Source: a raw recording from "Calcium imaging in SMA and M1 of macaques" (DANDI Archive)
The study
The authors used AAVs to express the calcium indicator GCaMP6f, mainly in projection neurons, in deep layers of the supplementary motor area (SMA) or primary motor cortex (M1) of four rhesus macaques. They imaged through implanted gradient-index lenses with a head-mounted one-photon miniscope while the awake animals rested or reached to touchscreen targets for reward.

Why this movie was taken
It is one of many recordings collected to compare activity at rest and during reaching, and to look for synchrony or repeating sequences. Here monkey F (female, 5 years) is at rest, with no task or stimulus; the site is SMA. Left: raw fluorescence, mostly out-of-focus glow. Right: the same field as dF/F, band-passed to remove glow, above each pixel's 25th percentile in the clip (black 0, white +2.2%). Active neurons appear as bright spots; fine speckle is noise, and tissue movement can outline vessels or steady spots. The clip lasts 29.8 s: 150 frames, 0.2 s apart, each averaging two raw frames (10 Hz), binned 4x4. It was cut around one randomly chosen event from the authors' table. Motion and bleaching were not corrected; the scale is not recorded, and the view may be rotated or mirrored.

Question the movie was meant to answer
Which neurons in the SMA field, if any, change their calcium signal at rest, when, and are any changes related in time?

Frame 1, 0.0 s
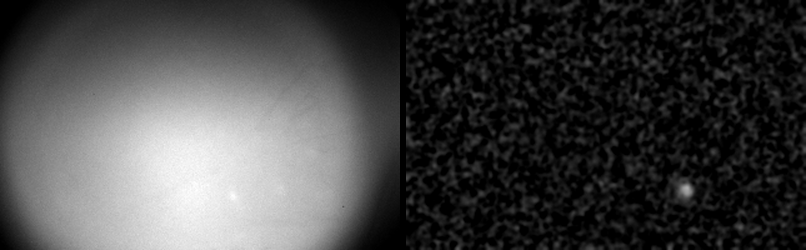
The tissue is deep-layer SMA, a medial frontal area that helps prepare and sequence movements. Its projection neurons send axons to motor cortex, striatum, brainstem and spinal cord. When such a neuron fires, voltage-gated channels let calcium into the soma; GCaMP6f binds it and brightens within tens to hundreds of milliseconds, then dims over several hundred milliseconds or longer as calcium is pumped out and the indicator releases it. The signal is therefore a smoothed trace of recent spiking, best at showing bursts and poor at resolving single spikes. With the monkey at rest, the clip tests whether these cells fire spontaneously, and whether they do so alone or together.

At this moment one neuron stands out. Its compact, soma-sized spot is above its own low level for the clip, and the same cell is visible in the raw fluorescence, so it was probably spiking shortly before or as the clip began; its onset is not recorded. A much fainter spot nearby could be a second, weakly active cell, but it barely exceeds the noise. The rest of the field shows no distinct activity, which fits sparse firing, though silent, unlabelled or out-of-focus neurons would look the same. Fine dark lines in the raw glow are probably blood vessels.

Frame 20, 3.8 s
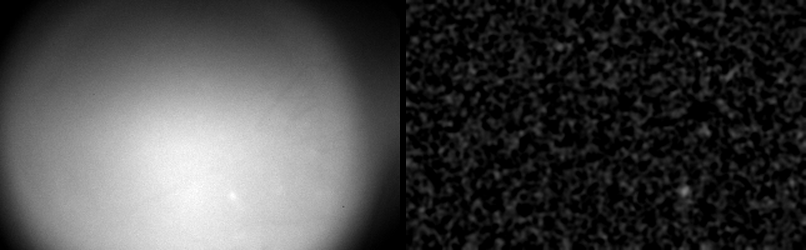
The active neuron fired again. Its GCaMP6f signal, already falling at 0.6 s, jumped between 0.8 and 1.2 s to the strongest level so far, then sank to about half by 2.4 s and to a weak but clear remnant by 3.8 s. A rise within 0.4 s fits a short burst of spikes driving calcium into the soma. The fall took over two seconds, longer than GCaMP6f usually needs after a few spikes, and it stalled between 3.0 and 3.6 s, so scattered later spikes or slow clearance of a large calcium load probably stretched it. Because the spot brightened and dimmed in place while the rest of the field stayed nearly flat, tissue movement is an unlikely cause.

A second, weaker spot well away from this cell appeared at 2.6 s, flickered through 3.2 s and was close to noise by 3.8 s. It may be another neuron, active over a second after the first cell's burst; one such pairing does not show they are linked.

The active cell is the fainter raw spot; the brightest raw spot stays steady. The faint neighbour suggested earlier did not persist and was probably noise.

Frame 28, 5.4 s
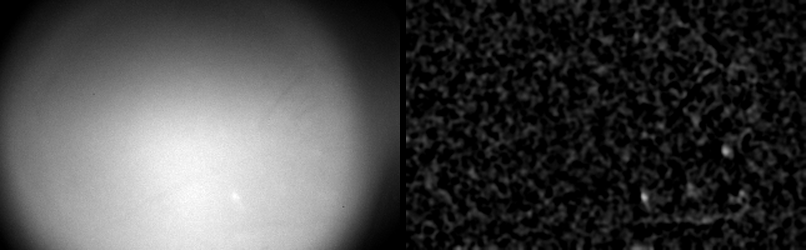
The brain tissue shifted inside the field, probably from a small body or head movement or a swallow, and most of what lights up at 5.4 s is probably displacement, not firing. The steady bright spot in the raw fluorescence moved sideways between 5.2 and 5.4 s. A sharp, elongated dF/F spot appeared at its new position, together with curved and linear outlines that may be vessel edges.

A compact spot above and to the side of the previously active cell appeared in the same 0.2 s. It could be a neuron starting to fire, but its timing makes a displaced steady cell at least as likely. A real GCaMP6f transient should fade over several hundred milliseconds, whereas a motion signal should end when the tissue returns.

Before the shift, the first neuron's signal kept sinking, faint through 4.6 s and close to noise from 4.8 s, without a clear new burst. Its calcium therefore took well over three seconds to clear after the 1.2 s peak.

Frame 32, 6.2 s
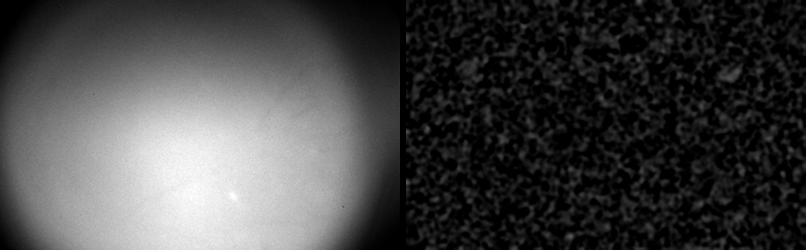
The tissue moved back at about 6.0 s and the apparent activity ended with it, so the 5.4 s event was displacement, not firing. The two sharp spots and the vessel-like outlines strengthened together at 5.6 s, persisted at 5.8 s, then nearly vanished by 6.0 s, just as the steady raw spot returned toward its earlier position. GCaMP6f releases calcium too slowly for two bright somata to go dark together within 0.2 s. The compact upper spot, left open in my last note, is therefore probably a steadily fluorescent cell that was carried sideways and back.

If the animal did move, no neuron shows the lingering calcium tail that a strong movement-related burst should leave, though a weak response could have been masked. The first neuron has not fired a clear new burst. A faint, elongated patch at 6.0 and 6.2 s, far from these cells, is probably a vessel edge in slightly shifted tissue, but an out-of-focus neuron is possible.

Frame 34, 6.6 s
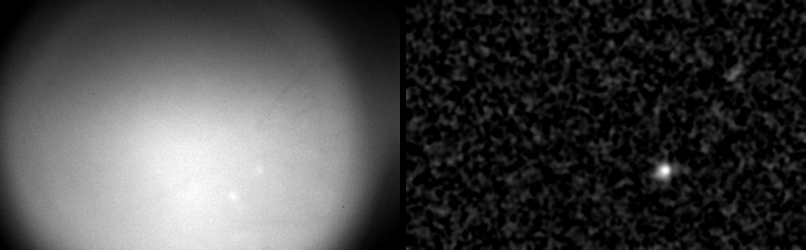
A different neuron has fired, with an abrupt onset. It lies between the first neuron and the brightest cell, set off from the first neuron by about eight times the largest tissue shift at 5.6 s, so it is not the same soma displaced. At 6.4 s it is only a faint hint, hardly above noise; by 6.6 s GCaMP6f there is near the top of the display range and a faint soma appears at the same place in the raw fluorescence. A jump this large within 0.2 s suggests several spikes in a brief burst, although their number cannot be read from the signal. Unlike at 5.4 s, the steady raw spot has not moved and no vessel outlines appear, so this is calcium entry, not displacement. A lingering decay would confirm it.

The first neuron stays at noise and no other cell brightens, so this burst looks solitary. It began roughly half a second after the tissue settled, so it could relate to the probable movement, but one coincidence cannot separate that from spontaneous firing. The faint distant patch persists without a clear rise, and its origin remains unresolved.

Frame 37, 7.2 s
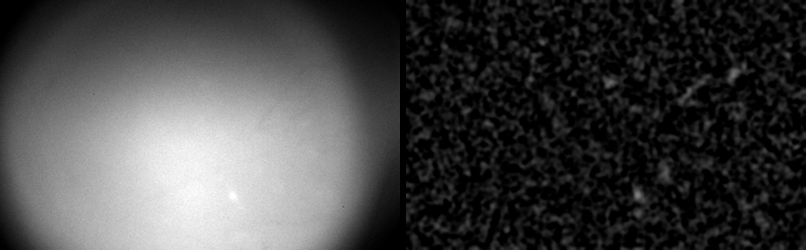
The burst at 6.6 s is now confirmed as calcium entry: the neuron's GCaMP6f signal fell stepwise in place through 6.8 and 7.0 s, leaving a faint, smeared trace at 7.2 s. With no renewed rise, firing probably stopped or became sparse while calcium was pumped out and the indicator released it. The signal halved within about 0.4 s, much faster than the roughly 1.2 s the first neuron needed after its 1.2 s burst. These are two different cells, so the contrast may reflect burst length, calcium handling or indicator level.

The steady bright cell gained a weak signal at 7.2 s without moving in the raw fluorescence, unlike at 5.4 s, so it may be starting to fire about 0.6 s after the other neuron. A faint spot also lit at the place that flickered near 2.6 s. An oblique streak close to the dark vessels in the raw glow appeared with them; it lines up with the distant patch, which strengthens a vessel reading for both. A very slight shift or vessel change could explain the streak, but no sideways displacement accompanies it. One short delay between two cells does not show a link.

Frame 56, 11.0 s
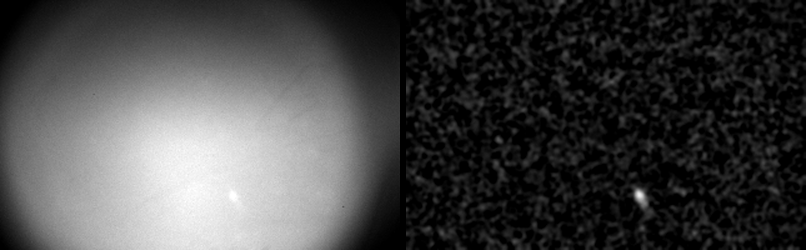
The brightest neuron probably fired twice in this interval. Its GCaMP6f signal grew from 7.2 s to a clear level at 7.4 s, held through 8.4 s and faded from 8.6 s; it was near noise at 10.4 s, began to rise at 10.6 s and was strong by 11.0 s. The raw spot did not move during either rise and no vessel outlines accompany the second, so calcium entry fits better than displacement. The signal follows the soma and a short tail that may be a proximal dendrite. Slight refocusing of this cell remains possible, but vessel contrast did not change with its signal.

The faint spot farther up, in the place that flickered near 2.6 s, now looks like a weakly active neuron: it persisted after the oblique streak faded, was strongest around 9.2 to 9.4 s, and was nearly lost by 11.0 s. Another spot just below it was bright only at 7.8 s and weak at 8.0 s, perhaps a brief transient. The neuron that burst at 6.6 s gave a small second signal at 9.8 to 10.0 s. The elongated distant patch held a steady low level until about 10.0 s and then faded; its vessel-like orientation leaves its origin open.

The 6.6 s neuron led the brightest cell by about 0.6 s the first time and about 0.8 s the second. These staggered signals give no evidence of synchrony, and two similar delays are too few to establish a sequence.

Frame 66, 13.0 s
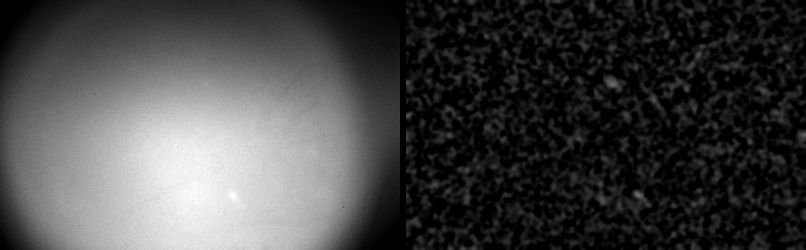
The brightest neuron probably did fire. Its GCaMP6f signal peaked at 11.2 s, stayed fairly strong to 11.8 s, then weakened through 12.4 s and was faint by 13.0 s. This gradual loss, with the raw spot unmoved, fits calcium clearance after a burst and makes the refocusing I considered at 11.0 s less likely, though not excluded.

Another soma lit up between 11.8 and 12.0 s, where a faint raw spot also lies. It is neither the first neuron nor the 6.6 s neuron, and it probably is the steady cell that the tissue shift carried sideways at 5.4 s. This time it brightened in its resting place and not at the displaced position, so a small, brief burst is the better reading. It had halved by 12.2 s and was lost by 12.6 s. Faint curved outlines appear at 12.0 s, but the brightest cell shows no measurable shift. The new soma brightened a little over a second after the brightest cell began to rise, so the two were not synchronous, and one such delay does not establish a sequence.

By 13.0 s the upper faint spot had returned in exactly its earlier place, with a faint oblique streak nearby but no measurable displacement. Recurrence at one site favours a weakly active neuron over tissue movement.

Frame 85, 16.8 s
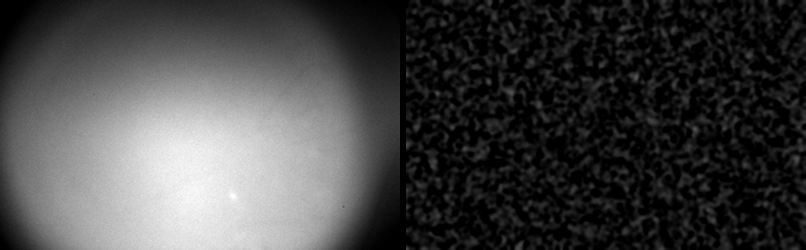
The upper faint spot behaves like a weakly active neuron. Its GCaMP6f signal grew from about 13.0 s to a modest peak at 13.8 s, stayed in place at 14.2 s after the oblique streak had gone, dimmed by 14.8 s and was lost by 15.4 s. That slow course fits low-rate firing followed by calcium clearance, although slow focus drift is possible.

At 13.6 s the neuron that burst at 6.6 s lit again, for about 0.4 s, and was gone by 14.2 s. It appeared exactly where it fired before and the brightest cell did not shift, so a short burst is likely. It overlapped the upper neuron, which had started to rise roughly half a second earlier, so the two were active together without a shared onset. A broader patch lower in the field faded over the same time and is unlike a single soma. The brightest cell kept only a faint signal and did not follow this burst as it had after 6.6 s. A small signal beside that cell at 15.6 s did not last and could be noise or an edge.

By 16.8 s no neuron rises clearly above noise, so the overlap at 13.6 s did not develop into sustained group activity.

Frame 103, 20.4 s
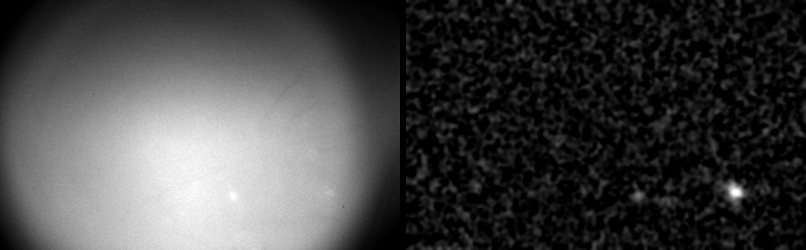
A neuron near the edge of the field, not seen active before, fired a strong burst. Its GCaMP6f signal left noise between 20.0 and 20.2 s and reached the top of the display range by 20.4 s, when its soma appeared in the raw fluorescence. It lies more than ten times the largest earlier tissue shift away from the first neuron. No vessel outlines accompany it at 20.4 s and the brightest cell has not visibly moved, so spike-driven calcium entry fits better than displacement.

The brightest cell became active earlier, at 17.8 s, and held a moderate signal through 20.2 s, strongest near 19.0 s, before dipping at 20.4 s. A plateau of over two seconds suggests repeated low-rate spiking topping up calcium. Focus drift could mimic it, but vessel contrast stayed even. Elsewhere, a small spot far from the other cells lit at 17.0 s and faded within 0.4 s, perhaps a brief burst in yet another neuron.

The brightest and edge cells overlap, but their onsets are about 2.4 s apart, so this is not synchronous firing. Faint vessel-like streaks at 19.8 s came just before the burst but without measurable displacement, so a link to movement remains a guess.

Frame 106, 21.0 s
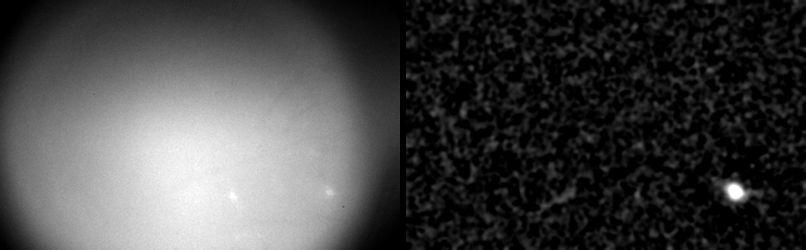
The edge neuron kept firing, so 20.4 s caught its burst on the way up and not at its peak. Its GCaMP6f signal grows through 20.6 s and saturates a wider part of the soma by 20.8 s, while the cell becomes plainer in the raw fluorescence. The raw signal climbs almost steadily from 20.0 to 20.8 s and is level at 21.0 s. Calcium therefore entered faster than the cell cleared it for about 0.8 s and is now roughly in balance, which points to repeated spikes, unlike the brief 6.6 s burst in another neuron that began to decay almost at once. The dim halo around the soma is probably scattered light, though nearby dendrites may contribute.

The brightest cell weakens and is near noise at 21.0 s, so it did not join the burst. One such crossover does not show that one cell inhibits the other. A faint oblique streak at 21.0 s may be a vessel edge, but the neuron's sustained growth in place is not explained by that.

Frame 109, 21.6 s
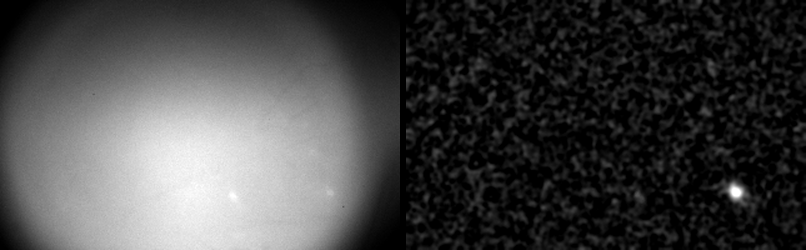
The edge neuron has passed its peak and is now clearing calcium, so its strong firing probably stopped or slowed around 21.0 s. The saturated core of its GCaMP6f signal shrinks stepwise in place from 21.0 to 21.6 s, and the soma loses about 40% of its raw signal without visibly moving. The centre is still at the top of the display range at 21.6 s, whereas the 6.6 s burst in another neuron was nearly gone after the same time. A larger calcium load from a longer burst could explain this, as could differences between the cells or a few continuing spikes.

The brightest cell shows a faint signal at 21.2 and 21.4 s that weakens by 21.6 s. This could be a few spikes or residual calcium, and it is too weak to count as joining the burst. The oblique streak is gone by 21.2 s while the neuron stays bright, which further separates its signal from movement.

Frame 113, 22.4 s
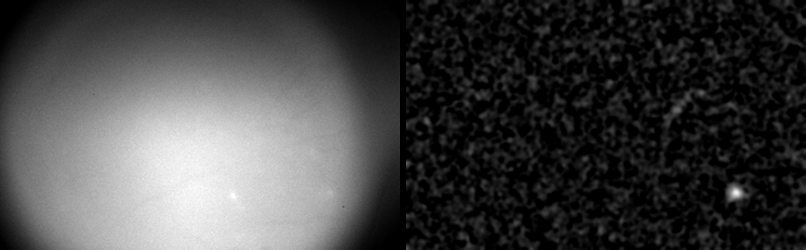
The edge neuron is still clearing calcium from its long burst and shows no sign of firing strongly again. Its GCaMP6f signal falls in small steps in place. The saturated core shrinks through 22.0 s, and by 22.4 s only the centre is near the top of the display range, while the soma has faded to about a third of its peak in the raw fluorescence. Half of the raw peak was lost about a second after the maximum. A large calcium load is the simplest explanation for so slow a fall, although sparse late spikes could also prolong the tail.

A faint curved line emerges at 22.2 s and sharpens by 22.4 s, close to oblique dark vessels in the raw glow. It is probably a vessel edge, brought out by a shift too small to measure or by the vessel itself. The brightest cell stays at noise level from 22.0 s, so no second neuron clearly follows the burst.

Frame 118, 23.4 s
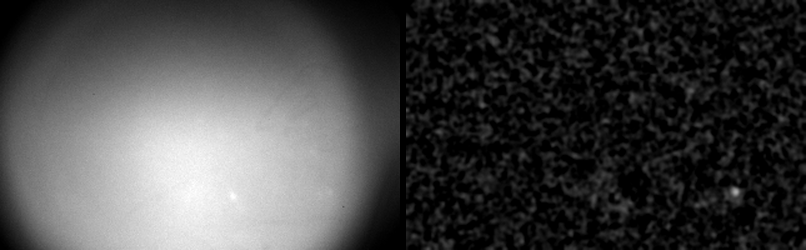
The edge neuron is still clearing the calcium from its long burst, and nothing suggests a second strong burst. Its GCaMP6f signal shrinks and dims gradually in place from 22.4 to 23.4 s, ending as a small, moderate spot still distinct from noise, at about a fifth of its raw peak. The tail now outlasts the burst's last strong point by about 2.4 s. Heavy loading may occupy this cell's pumps and buffers for longer, but sparse late spikes too weak to reverse the fall could do the same, and no smaller burst of this cell is available for comparison.

The curved line is gone by 22.6 s while the soma stays bright, so the two have different causes. The soma's outline remains uneven at 22.8 s without measurable tissue movement. A dim, broad patch beside the brightest cell at 23.4 s may be a slight shift or out-of-focus activity. No other neuron clearly fires.

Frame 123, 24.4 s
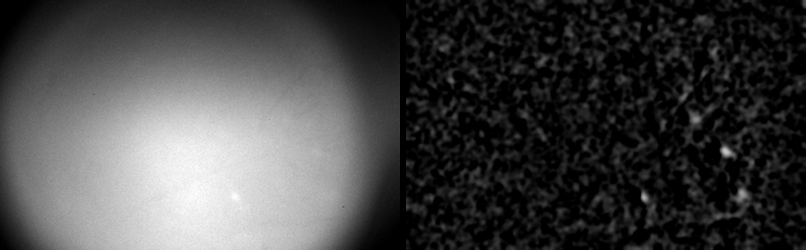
The tissue shifted again by 24.4 s, so the several spots that light up together are better explained by displacement than by synchronous firing. The brightest cell moves slightly sideways in the raw fluorescence, and its dF/F signal appears as a sharp, off-centre spot. A compact spot above the edge neuron appears just beside the resting place of the neuron that lit briefly at 12.0 s, in the same displaced position as at 5.4 s, so it is probably that steadily fluorescent soma carried sideways. Another spot farther up and vessel-like streaks appear with it. The shift may have begun by 24.2 s, when the edge neuron's spot was smeared. A real burst hidden beneath the shift cannot be excluded; a signal that lingers after the tissue returns would reveal one.

Before this, the edge neuron was still clearing calcium. Its GCaMP6f signal dimmed in place to a weak spot at 24.0 s, about 3 s after the burst's last strong point. Its broader, offset spot at 24.4 s is therefore not good evidence of new spiking.

The broad patch beside the brightest cell persisted, changing shape, until 24.0 s and was gone by 24.2 s. That is unlike a single soma, and its origin, out-of-focus activity or slight movement, remains unclear.

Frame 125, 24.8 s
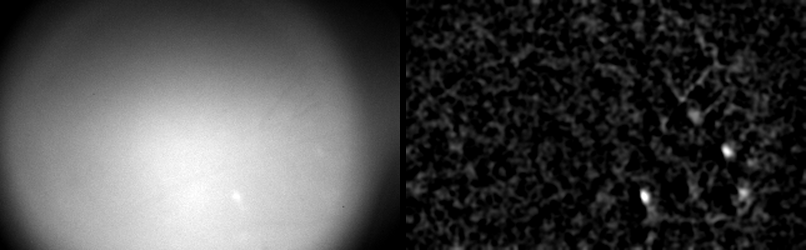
The tissue is still displaced and has moved a little further, so nothing here shows the neurons starting to fire together. The brightest cell sits farther to the side in the raw fluorescence by 24.6 s, and its dF/F signal intensifies along the edge it moved toward, as expected when a steady soma slides onto darker background. The compact spot above the edge neuron strengthens over the same frames and coincides with a faint raw spot, as expected if it is the displaced soma that was active at 12.0 s. Branching, vessel-like lines sharpen too, much as in the 5.4 s episode. That shared growth points to one mechanical cause, although extra calcium in either bright cell could be hidden within it.

The edge neuron keeps a modest, uneven signal that brightens slightly at 24.6 s without a sustained rise. Residual calcium plus displacement could explain this, so no new burst is evident. The test remains whether any signal lingers once the tissue returns.

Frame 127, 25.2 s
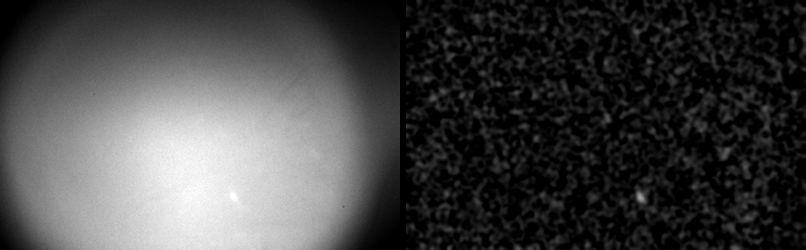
The tissue is sliding back, and most of the apparent activity is leaving with it, so the 24.4 s episode was mainly displacement and not cells firing together. The brightest cell moves back in the raw fluorescence at 25.0 s and has essentially reached its resting place at 25.2 s. The vessel-like lines are nearly gone by 25.0 s, and the compact spot above the edge neuron falls from near saturation to a trace within 0.4 s, faster than GCaMP6f usually lets a strong burst fade.

The spot farther up outlasts the vessel lines at 25.0 s but is lost by 25.2 s. That abrupt end gives little support for firing. It lies well away from the weakly active upper neuron of 13.0 to 15.0 s, so it says nothing about that cell.

The edge neuron is close to noise by 25.2 s, about 4 s after its burst's last strong point, so its remaining calcium load is probably small. The brightest cell alone keeps a moderate, compact signal although it is back in place, which favours some firing during or just after the shift; persistence would strengthen that reading.

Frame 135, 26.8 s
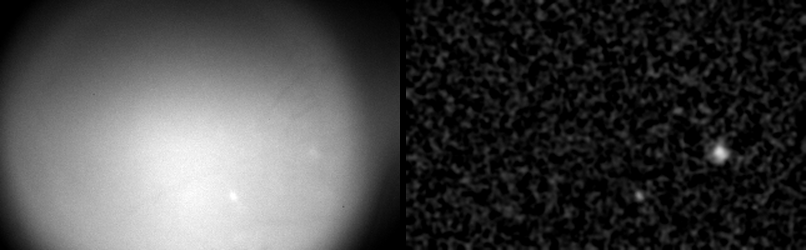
The neuron that lit briefly at 12.0 s has started a stronger burst. It was a faint, diffuse patch at 26.0 s and was lost in noise at 26.2 s; its GCaMP6f signal was then clear by 26.6 s and strong by 26.8 s, when the soma also stood out in the raw fluorescence. It lies at this cell's resting position, away from the edge neuron, which stays at noise. Growth in place, without vessel outlines, fits spikes loading the soma with calcium. The peak may still be ahead.

The brightest cell probably fired as well. Its signal dipped at 25.4 s, strengthened by 25.8 s with its raw spot unmoved, held through 26.2 s and weakened by 26.8 s. A fresh rise after the tissue settled favours calcium entry over an incomplete return.

Near 11 to 12 s too, the brightest cell led this same neuron by roughly a second, and near 18 to 20 s it led the edge neuron by over two seconds. Its rise near 7.2 s was not followed by either cell, so this loose order could be chance and is not synchrony.

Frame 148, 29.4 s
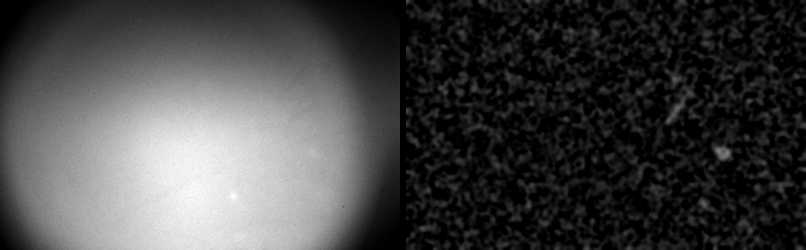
The neuron's strong burst ended soon after 27.0 s, and it then cleared calcium slowly, perhaps with a few more spikes. Its GCaMP6f signal peaked at 27.0 s, little higher than at 26.8 and 27.2 s. By 27.4 to 28.0 s the raw signal had dropped to about 60% of its peak and paused there, then it stepped down to roughly a third from 28.4 to 29.4 s. The overall trend is downward, but the two pauses would fit scattered spikes partly replacing the calcium being removed. A cell that simply clears slowly, as the edge neuron did after 21 s, could look similar through the noise.

The brightest cell's weak signal faded into noise by 28.2 s without a new rise, so it did not share this later activity. An oblique streak returned at 29.4 s without measurable displacement; with it came a faint spot below the neuron and an uneven soma outline, which are poor evidence of firing. Across the clip, the active cells fired at staggered, sometimes overlapping times, with no convincing synchrony or fixed sequence.

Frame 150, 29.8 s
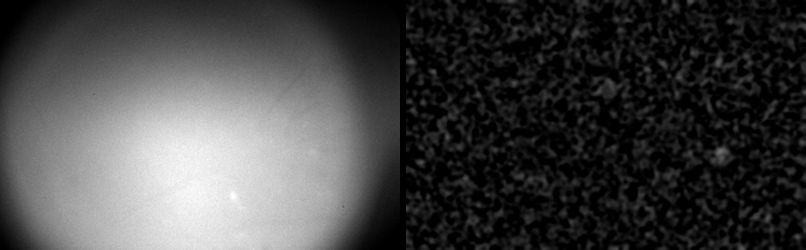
The neuron that burst near 27 s ends the clip weakly active or still clearing calcium, with no new burst. Its GCaMP6f signal dims and smears at 29.6 s, then returns slightly as a broader, fainter spot in the same place at 29.8 s, while its raw signal stays flat. That small rebound is no real evidence for new spikes. The oblique streak changes position at 29.6 s and is gone by 29.8 s, yet the brightest cell does not move measurably, so any tissue shift is very slight.

The faint spot below this neuron is lost by 29.6 s, supporting my doubt that it was firing. A dim, rounded patch emerges by 29.8 s at the site of the upper neuron that was weakly active near 9 and 14 s. It may be firing again, but the signal is barely above noise and the clip ends before its decay can be tested. The brightest cell stays near noise, so these last frames add no evidence for synchrony.

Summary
Spikes admit calcium into SMA projection neurons; GCaMP6f reports it as a rise that outlasts the firing. At rest, few labelled cells were active, mostly at different times.

Six sites showed convincing or repeated signals. The first neuron was already active at 0.0 s, burst at 1.0 to 1.2 s and faded by about 4.8 s. A second neuron, between it and the brightest cell, burst at 6.6 s and gave smaller signals at 9.8 and 13.6 s. The brightest raw cell was probably active four times: 7.2 to 8.4, 10.6 to 12.6, 17.8 to 21.4 and 25.2 to 27.2 s. An edge neuron burst once, from 20.2 to 21.0 s, and cleared over about 4 s. A fifth neuron lit briefly at 12.0 s and burst at 26.6 to 27.2 s. A weak upper neuron came and went near 2.6, 7 to 11 and 13 to 15 s. Two further spots lit for 0.2 to 0.4 s, at 7.8 and 17.0 s. The tissue moved measurably only twice, at 5.4 to 5.8 and 24.4 to 25.0 s, and displacement dominated those frames.

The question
The movie answers partly. It clearly shows that some neurons change calcium at rest. The strongest case is the edge neuron, which rose and decayed in place in both the raw fluorescence and dF/F; the bursts at 1.0, 6.6 and 26.6 s are nearly as clear, in three other cells. The brightest cell's signals and the upper neuron's are probable firing. They come without measurable movement, and vessel contrast did not follow the brightest cell's signal, but slight refocusing of one cell cannot be excluded. Timing is mainly staggered. The brightest cell's 17.8 s onset precedes the edge neuron's by about 2.4 s. The simultaneous spots at 5.4 and 24.4 s are displacement. At 13.6 s the second and upper neurons overlapped without a shared onset and without movement. Some short delays recurred: second neuron to brightest cell, 0.6 to 0.8 s (6.6 and 9.8 s, but not 13.6 s); brightest cell to fifth neuron, about a second (near 11 and 26 s, but not after 7.2 or 17.8 s). Two repeats each, with failures, do not establish a sequence, and thirty seconds cannot exclude one.

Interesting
1. Decay differed between cells. The edge neuron's raw signal took about 1 s to halve and about 4 s to reach noise, the first neuron took about 1.2 s to halve, and the second neuron about 0.4 s. Burst length, calcium handling, indicator buffering or sparse late spikes could explain this. Each cell gave at most one large burst, so the cause is uncertain. Simultaneous electrical recording, or comparing decay with burst size within one cell over a longer recording, would test it.

2. The brightest cell held an intermediate level for over two seconds from 17.8 s, without moving. This could mean sustained low-rate firing, distinct from bursting. Confidence is moderate, since local focus change could mimic it. The fifth neuron's pauses after 27.2 s are weaker evidence, because its signal still declined. Spike inference on motion-corrected traces, checked against steady cells and vessels, would help.

3. Both measured tissue shifts were followed by activity: the second neuron 0.6 s after the tissue returned at 6.0 s, and the brightest cell and fifth neuron from 25.2 and 26.4 s after the return near 25.2 s. SMA cells might respond around small spontaneous movements, but other bursts, including the edge neuron's, had no measurable shift before them, so confidence is low. Synchronized video, muscle recording or accelerometry across many rest periods, with shuffled event times, would test it.

